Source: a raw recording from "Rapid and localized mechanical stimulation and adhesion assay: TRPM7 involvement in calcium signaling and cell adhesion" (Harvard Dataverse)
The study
The authors vibrate the gel beside human umbilical vein endothelial cells (HUVECs) with a glass probe and image intracellular calcium. One series varies the gel coating; the other compares TRPM7 siRNA (TRPM7 is an ion channel with a kinase domain) with non-targeting siRNA.

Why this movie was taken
It is one of many recordings, a non-targeting siRNA control (siRNA 2 days earlier), on fibronectin-coated 20 kPa polyacrylamide at 37 C. Left: DIC. Right: same field, YPet/ECFP ratio of the Cameleon calcium sensor, higher meaning more calcium; log scale, blue <=1.5, cyan 2.0, green 2.7, yellow 3.7, red >=5. Brightness follows sensor fluorescence; colour in dim areas is unreliable. Widefield 40x; pixel size not recorded (about 0.4 µm, inferred). 30 frames over 529 s, unevenly spaced: every 10 s to 40 s, every 30 s to 220 s, then 294 and 299 s, every 10 s to 439 s, every 30 s to the end. The stimulus (about 207 Hz, brief, probe set about 6 µm from the cell edge, then lifted) fell in the pause between frames 11 and 12 (220-294 s); it is not filmed and the probe position is not logged. Channels were smoothed, background-subtracted and aligned, without bleach or drift correction.

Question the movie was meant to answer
Does the calcium ratio differ before and after the vibration in a control-siRNA cell, and if so where, by how much and for how long?

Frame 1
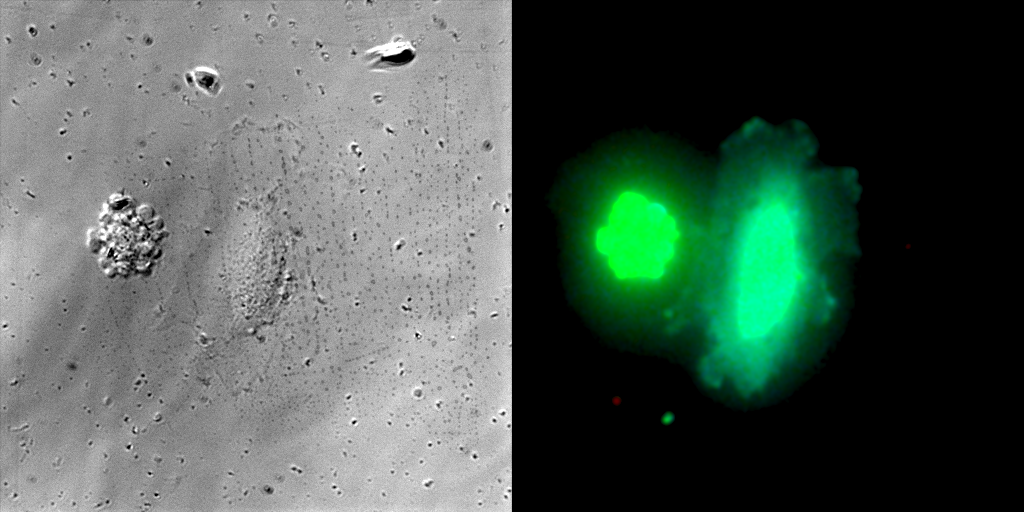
A spread endothelial cell sits at rest on a fibronectin-coated gel, with a thick granular body around its nucleus and thin, ruffled lamellae beyond both ends and along its flank. Integrins couple its actomyosin cytoskeleton to the fibronectin, so moving the gel should load its adhesions and membrane. In endothelial cells generally, pumps hold cytosolic calcium near 100 nM, and force can raise it by opening channels such as TRPM7 or by triggering release from the endoplasmic reticulum. In other HUVECs on vibrated gels, the response needed external calcium and became mainly local when stores were emptied [PMC3203865]. Cameleon reports calcium because calcium-bound calmodulin folds onto its partner peptide, increasing FRET. Non-targeting siRNA should leave TRPM7 in place, so this cell tests the normal response to vibration.

For now the spread cell's ratio is low and remarkably even, about 2.3 in the body and in both lamellae, with no hot spot or wave front. The lamellar values are less secure because those regions are thin and dim. One frame cannot show that this baseline is steady.

Its neighbour is rounded and covered in blebs, with a somewhat higher ratio, near 2.55. It is probably dying or badly stressed, although detachment or mitotic rounding could also round a cell. The glow around it is mostly out-of-focus light, so it makes a poor comparison cell.

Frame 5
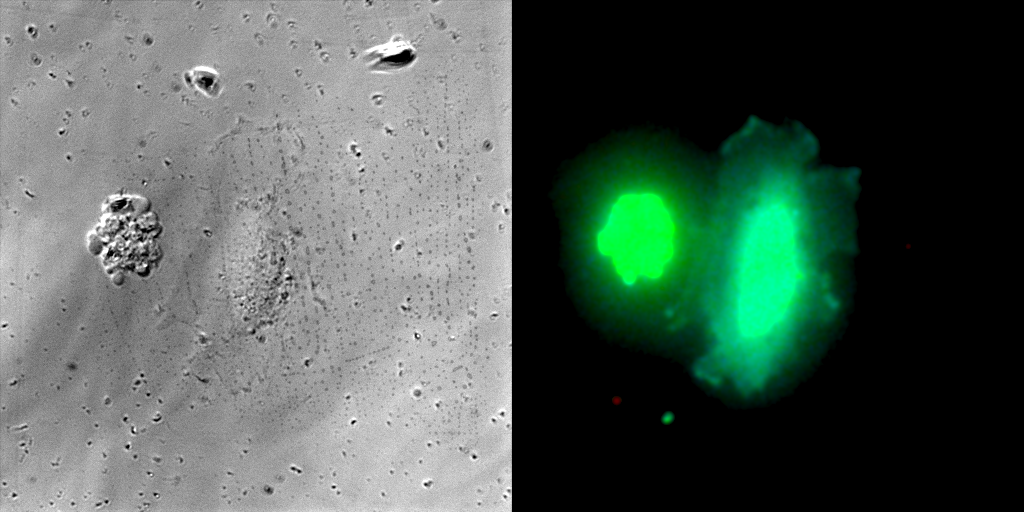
The spread cell holds its calcium steady while its edges stay active. Its body remains at about 2.3 with no spike or travelling wave, as expected if pumps are balancing leak; by the schedule these frames cover 0 to 40 s at 10 s spacing, so only transients shorter than that could be missed. Meanwhile the lamella at one end gains a sharper peak and rim, and a lobe at the other condenses a thicker rim and edges outward by perhaps 1-2 µm. Branched actin growth probably drives this remodelling, which proceeds without a resolvable change in bulk calcium.

The rounded neighbour is still blebbing: a large, clear bleb swells on one side and another emerges opposite by 40 s, while its surface outline keeps changing. Cortical contraction probably drives cytoplasm into patches where membrane has come off the cortex. Such turnover suggests working actomyosin and ATP, so the cell is not inert, but apoptosis remains possible. Brief low-ratio spots at its margin are more likely bleb motion between the two exposures than calcium changes.

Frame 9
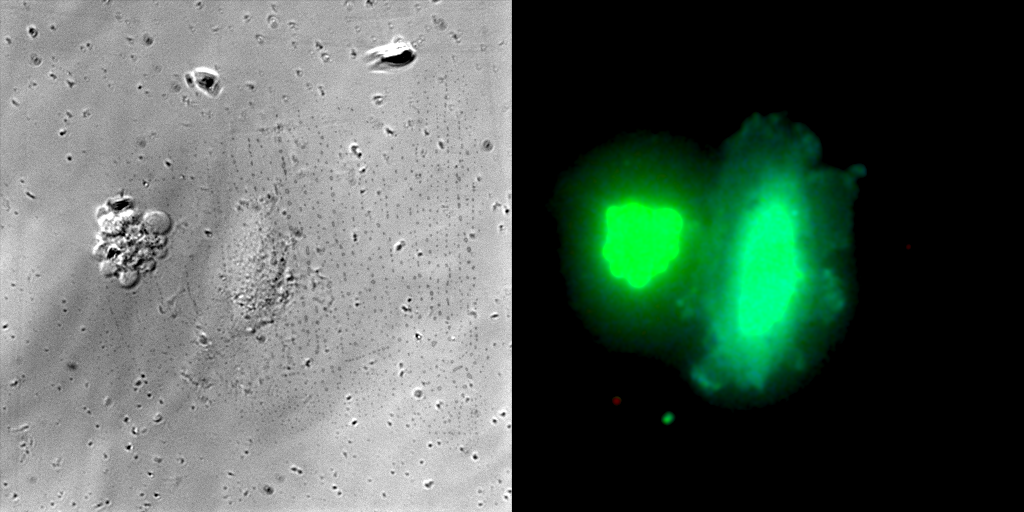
The spread cell keeps its calcium close to its set-point while its margin goes on remodelling. By the schedule these frames run from 40 to 160 s at 30 s spacing. Its body creeps from about 2.3 to 2.35, evenly along its length and in both lamellae, without a local flare. So uniform and slow a rise could be a slight change in resting calcium or sensor drift, and a brief transient could easily be missed at this spacing. Meanwhile the pointed, smooth-rimmed lamella becomes scalloped and knobbly, and small folds gather along the flank away from the neighbour. Probably parts of the actin-driven edge that adhere weakly are lifting and folding into ruffles.

The neighbour still blebs without a lasting ratio change. The earlier large bleb shrinks as a new one swells toward the spread cell within one 30 s step, then persists to the next frame. Probably pressure inflates each bleb quickly before the cortex rebuilds and pulls it in. The low-ratio spots sit on changing blebs and vanish by the next frame, which supports the motion explanation.

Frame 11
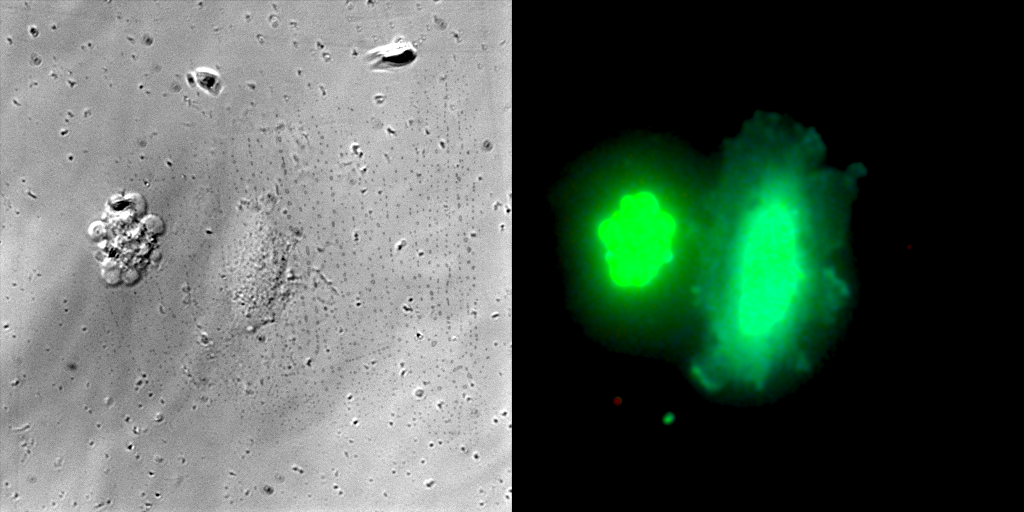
The spread cell reaches the end of its rest period quiet, with its body at about 2.35-2.4. By the schedule this is the 220 s frame, the last before vibration. The slow upward creep continues, amounting to about 0.07 since the start, and the neighbour has crept up by a similar amount, from 2.55 to 2.6. Because unlike cells share it, sensor drift such as faster ECFP bleaching is a likely cause, so this baseline is quiet but not perfectly flat. With 30 s gaps it cannot exclude brief transients.

Its edges are still folding and, at one end, withdrawing. At the end nearest the neighbour's side, an irregular patch condenses into a narrow curved ridge along the margin, while the thin sheet beside it dims and its tip pulls back slightly. A fold on the far flank becomes longer and sharper. Probably actin is lifting poorly attached lamella into ruffles. The ridge brightens without a local ratio rise, suggesting thicker cytoplasm rather than calcium entry.

The neighbour's large bleb facing the spread cell shrinks while others swell elsewhere, leaving several medium blebs around it, with no resolvable change in bulk calcium beyond that creep.

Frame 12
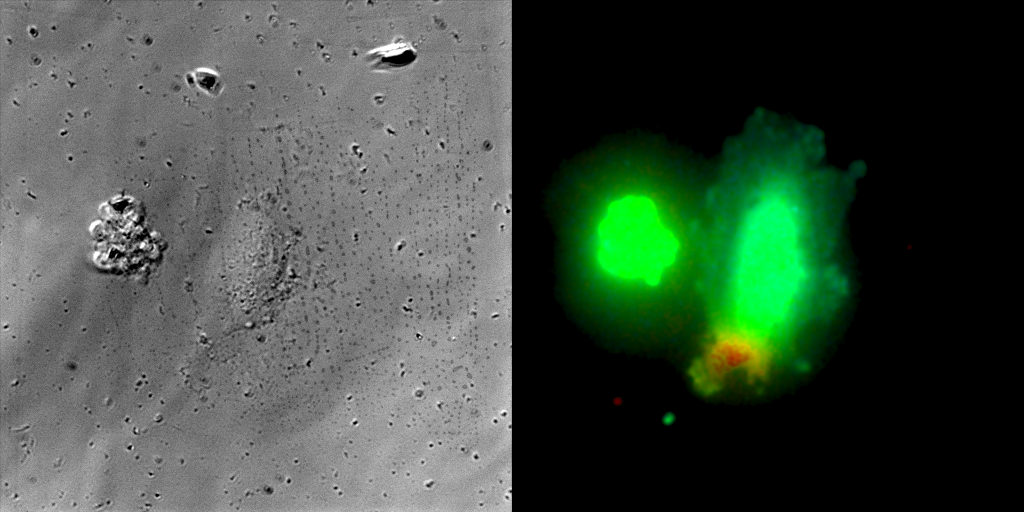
The spread cell now has a strong, localised calcium rise. By the schedule this is the 294 s frame, the first after vibration, so up to 74 s have passed since the previous one. At the end that carried the curved ridge, the ratio climbs from about 2.35 to 4.0-4.4 in a core where the cell body meets the lamella, and to about 3.3 in the outer lobe. The near third of the body has already reached about 2.7, while the middle stays near 2.5 and the opposite lamella is at most marginally changed. The patch is broad and coherent, perhaps 25 µm across, so edge motion or dim-signal noise is unlikely to explain it.

Probably force opened channels there, TRPM7 among the candidates, or triggered local store release; a small membrane wound is also possible. Buffers and pumps may so far confine the calcium. The missing frames hide onset and any earlier peak, and the unlogged probe position leaves proximity untested.

The same end has also drawn back. The thin sheet beside the lobe has largely emptied, leaving a concave margin crossed by short strands that look like retraction fibres. Some withdrawal preceded the pause, so vibration or calcium-driven myosin contraction may have hastened it rather than begun it.

The neighbour's large clear blebs have shrunk into a more compact, lumpy surface, yet its ratio is only about 2.65. The response is therefore not shared by both cells.

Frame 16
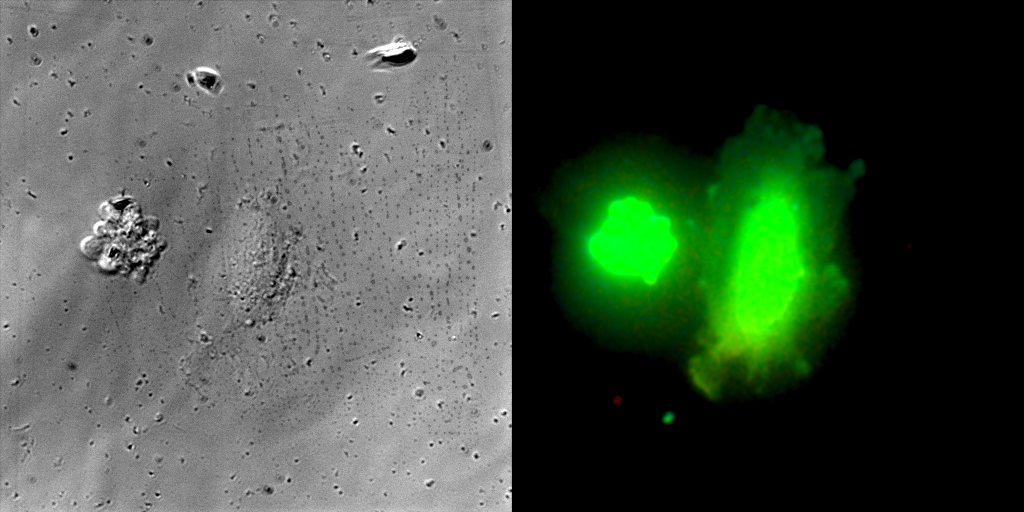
The spread cell is spreading and clearing its calcium load. By the schedule, these frames run from 294 to 329 s. Within 5 s the outer lobe climbs from about 3.3 to 4.2-4.5, catching up with the core, which holds near 4.1; then both fall, reaching about 3.1 by 329 s. Meanwhile calcium rises progressively away from the loaded end: the near body peaks near 3.05 at 299 s, the middle reaches about 2.85 and the far body 2.75 by 329 s. The opposite lamella also rises, from about 2.4 to 2.65, so the response becomes cell-wide though still graded.

The body rise has no sharp front, and its pace fits diffusion at roughly 40-50 µm²/s from the loaded end, slower than free calcium, about 220 µm²/s in cytosol [PMC4335178], as buffering would make it. Yet the rise averaged over the whole cell grows from about 0.25 to 0.44 by 309 s, suggesting that entry or store release was still adding calcium, unless the sensor's curved response exaggerates this. In other HUVECs on vibrated gels, cell-wide responses depended on IP3-linked store release [PMC3203865], so release probably contributes. The fall at the end argues against a large lasting membrane tear, but not against one that resealed.

The thin sheet at the loaded end goes on emptying, and sensor brightness where it joins the body also falls, as if cytoplasm is being withdrawn.

The neighbour blebs on at about 2.65-2.7, so it shows no matching response.

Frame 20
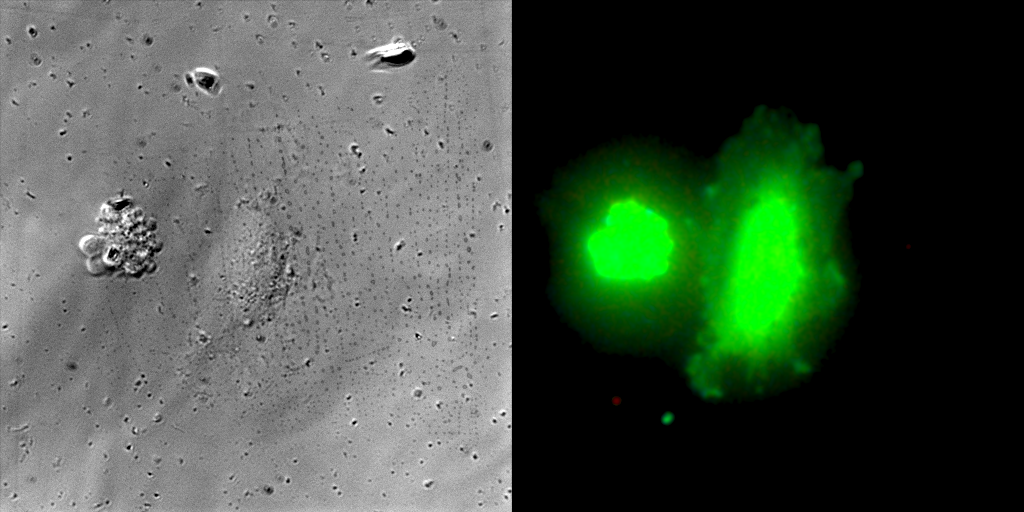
The spread cell's calcium evens out along its whole length and then begins to fall everywhere together. By the schedule these frames run from 329 to 369 s. The loaded end drops from about 3.1 to 2.75-2.8 by 349 s, meeting the body rather than falling below it. The middle of the body peaks near 2.86 at 329-339 s, the far body near 2.78 at 339 s and the opposite lamella near 2.7 at 349 s, so calcium is still arriving at the far end while the loaded end empties. By 369 s nearly all of the cell lies between 2.7 and 2.8, clearly above rest.

This later rise at greater distance suggests that redistribution, with pumping, accounts for much of the loaded end's quick fall. Once the gradient has gone, the remaining decline is slow and shared, as expected if pumps now set the pace. Only the outermost lobe reads slightly lower, near 2.7; its large membrane area per volume might help it clear, but it is dim. No second rise appears, so strong oscillation looks unlikely. The lobe's curved ridge breaks into small knobs, resuming pre-stimulus-like remodelling.

The neighbour enlarges clear blebs on its far side while holding near 2.7, with only transient low spots.

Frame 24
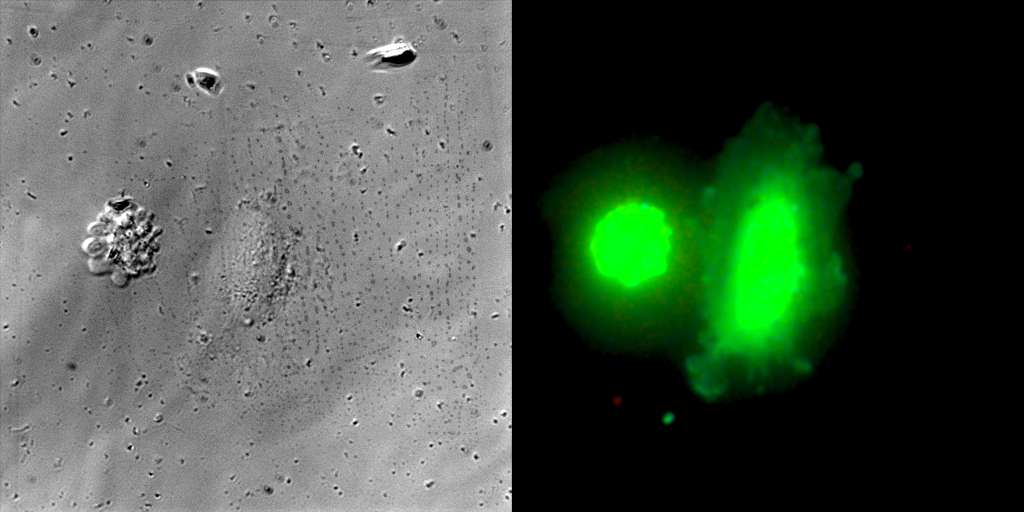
The spread cell is clearing more of its calcium load, and this phase is slow. By the schedule these frames run from 369 to 409 s. The body eases from about 2.75 to 2.7, evenly along its length, and the base of the loaded lamella follows it, from 2.77 to 2.66. The opposite lamella falls only from about 2.7 to 2.65, while the outer lobe drops furthest, to about 2.55. Now that no gradient runs along the body, diffusion can do little, so this slow tail probably reflects pumps working against calcium released gradually from buffers, or against some remaining leak. No second rise appears. The lobe is still above its resting 2.35, so there is no undershoot.

Actin remodelling continues as calcium falls: the opposite lamella draws out into a more pointed tip, and the knobs at the loaded end merge into a curled fold.

The neighbour's enlarged blebs shrink by 409 s, leaving a rounder cell ringed by smaller ones. Its ratio stays near 2.7, so bleb retraction again needs no clear change in bulk calcium.

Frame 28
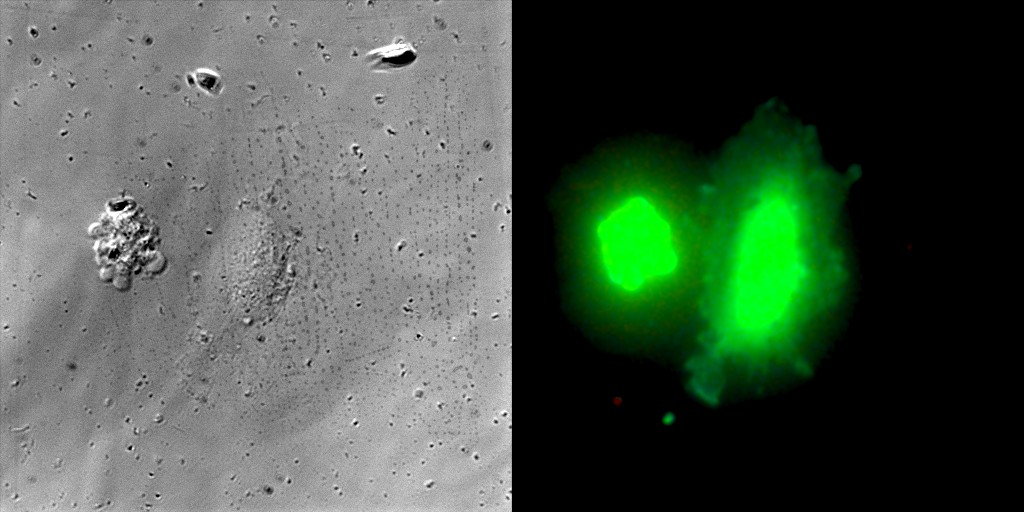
The spread cell's calcium fall is levelling off above where it started. By the schedule these frames run from 409 to 469 s, and the body edges down only from about 2.7 to 2.65-2.7, with the opposite lamella near 2.6 and the loaded lobe near 2.5. All remain above their values just before vibration, about 2.35-2.4. Part of the excess is probably sensor drift, because the neighbour has crept up by about 0.1 over the same period. The excess in the body is nearer 0.3, so incomplete calcium removal, a weak remaining leak or a raised set-point could supply the rest. YPet bleaching would lower the ratio and cannot explain it.

No second rise appears, so channels that opened have probably mostly closed and any wound must have largely resealed. The curled fold at the loaded end tightens into a narrower ridge, mostly in the last 30 s step, so ruffling outlasts the main calcium signal, as it preceded it.

The neighbour's outline turns angular as a new bleb swells toward the spread cell. A low-ratio spot marks that site one frame earlier, further evidence that such spots record bleb motion. Its bulk ratio stays near 2.7.

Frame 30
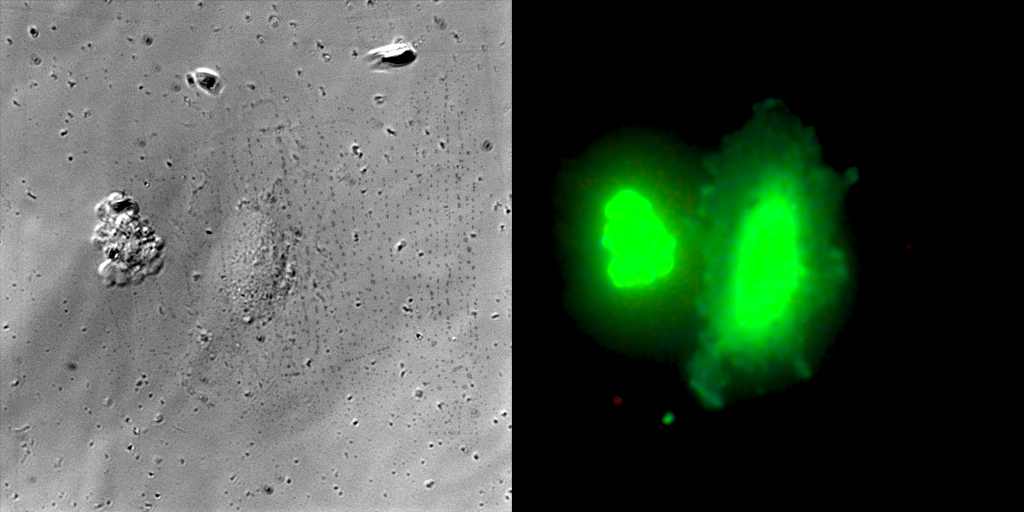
The spread cell settles at a plateau rather than back at its starting ratio. Its body stays at about 2.65-2.7, its opposite lamella near 2.6 and the loaded lobe near 2.5 through the last 60 s, so entry and pumping are probably balanced again, with no late rise. The body lies about 0.3 above the last frame before vibration; extending the pre-stimulus creep would account for roughly 0.1 of that, and the neighbour's rise is about the same. The remainder, 0.15-0.2, may be residual calcium or a raised set-point, but drift need not be linear. The ridge at the formerly loaded end persists with only small shape changes, and the thin sheet beside it has not refilled.

For this cell, then, the ratio did differ after vibration: at one end it rose by about three quarters, and in the middle of the body to about 2.85. The end lost half of its rise within about 20 s of the first post-stimulus frame and joined the body by 55 s; both then fell slowly to the plateau by about 440 s. The unfilmed onset hides the true peak and full duration. One control cell, with no sham probe or TRPM7-depleted partner here, cannot identify the channel or prove causation.

The neighbour swells a lobe at one end and elongates while its ratio holds near 2.7. A low-ratio spot on the new lobe is gone 30 s later, again fitting bleb motion. Its fate remains unresolved.

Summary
At rest, the spread endothelial cell balances calcium leak against pumping while actin remodels its edges. Its body ratio creeps evenly from about 2.3 to 2.4 from 0 to 220 s by the recording schedule, and the neighbour creeps up similarly, so sensor drift is likely. At 294 s, the first frame after vibration, one end has reached 4.0-4.4 in its core. By 299 s the outer lobe reaches 4.2-4.5, and the load then falls to about 3.1 by 329 s as calcium rises along the body to 2.75-3.0 and, later and less, in the opposite lamella. The body's pace suits buffered diffusion, but the cell-wide mean keeps growing until 309 s, so entry or store release probably continued. From about 350 s the gradient is gone and the whole cell declines slowly to a plateau near 2.65-2.7 by 440 s.

The loaded end also withdraws. Its thin sheet was already thinning before the pause, empties most between 220 and 294 s, and has not refilled by 529 s. The rounded neighbour blebs throughout, creeping from 2.55 to 2.7, with no matching response.

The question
Largely answered for size and place, only partly for duration. The ratio clearly differs: the 220 s frame shows a quiet cell, and those at 294 and 299 s show a rise of about three quarters at one end. The middle and far body rise by 0.4-0.45, peaking at 329-339 s, and the opposite lamella by about 0.35, peaking near 349 s. The end loses half its rise in about 20 s and joins the body by about 349 s. The cell does not return to its starting ratio: the body ends about 0.3 higher, of which drift may explain 0.1.

The 74 s pause hides onset and any earlier peak, so duration and maximum are lower bounds. Without the probe position, a sham approach or a TRPM7-depleted cell, this movie cannot establish cause, proximity or channel. Two other control recordings show how widely the response varies: one rises strongly along the whole cell, the other briefly and mainly at one end.

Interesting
The loaded end's lobe catches up with its core within 5 s (294-299 s), and the average over the cell rises until 309 s. This could mean continuing entry or store release as well as diffusion. I am sure of the rise but unsure of the mechanism. In other HUVECs on vibrated gels, cell-wide responses needed both external calcium and IP3-linked stores [PMC3203865]. Fast imaging through the stimulus, with external calcium removed or stores emptied, would separate these, and a membrane-impermeant dye would test for wounding.

The plateau above baseline could be residual calcium, a weak leak, a raised set-point or drift. I am confident that the ratio stays high, but not that calcium does. A calcium-insensitive sensor and unstimulated cells imaged on the same schedule would test it.

The loaded end's retraction coincides with the calcium rise but began before it. Peeling by the gel's motion, myosin contraction or ordinary remodelling could explain it. Imaging adhesions and inhibiting myosin would separate these.

The neighbour blebs repeatedly without a resolvable change in bulk calcium. In colon carcinoma cells, calcium rises sharply inside expanding blebs [PMC7817837], and signals that brief and local would be missed here. Its missing response may reflect distance, poor adhesion or ill health. Faster imaging would test the bleb cycle, annexin V its viability, and stimulating beside it its responsiveness.

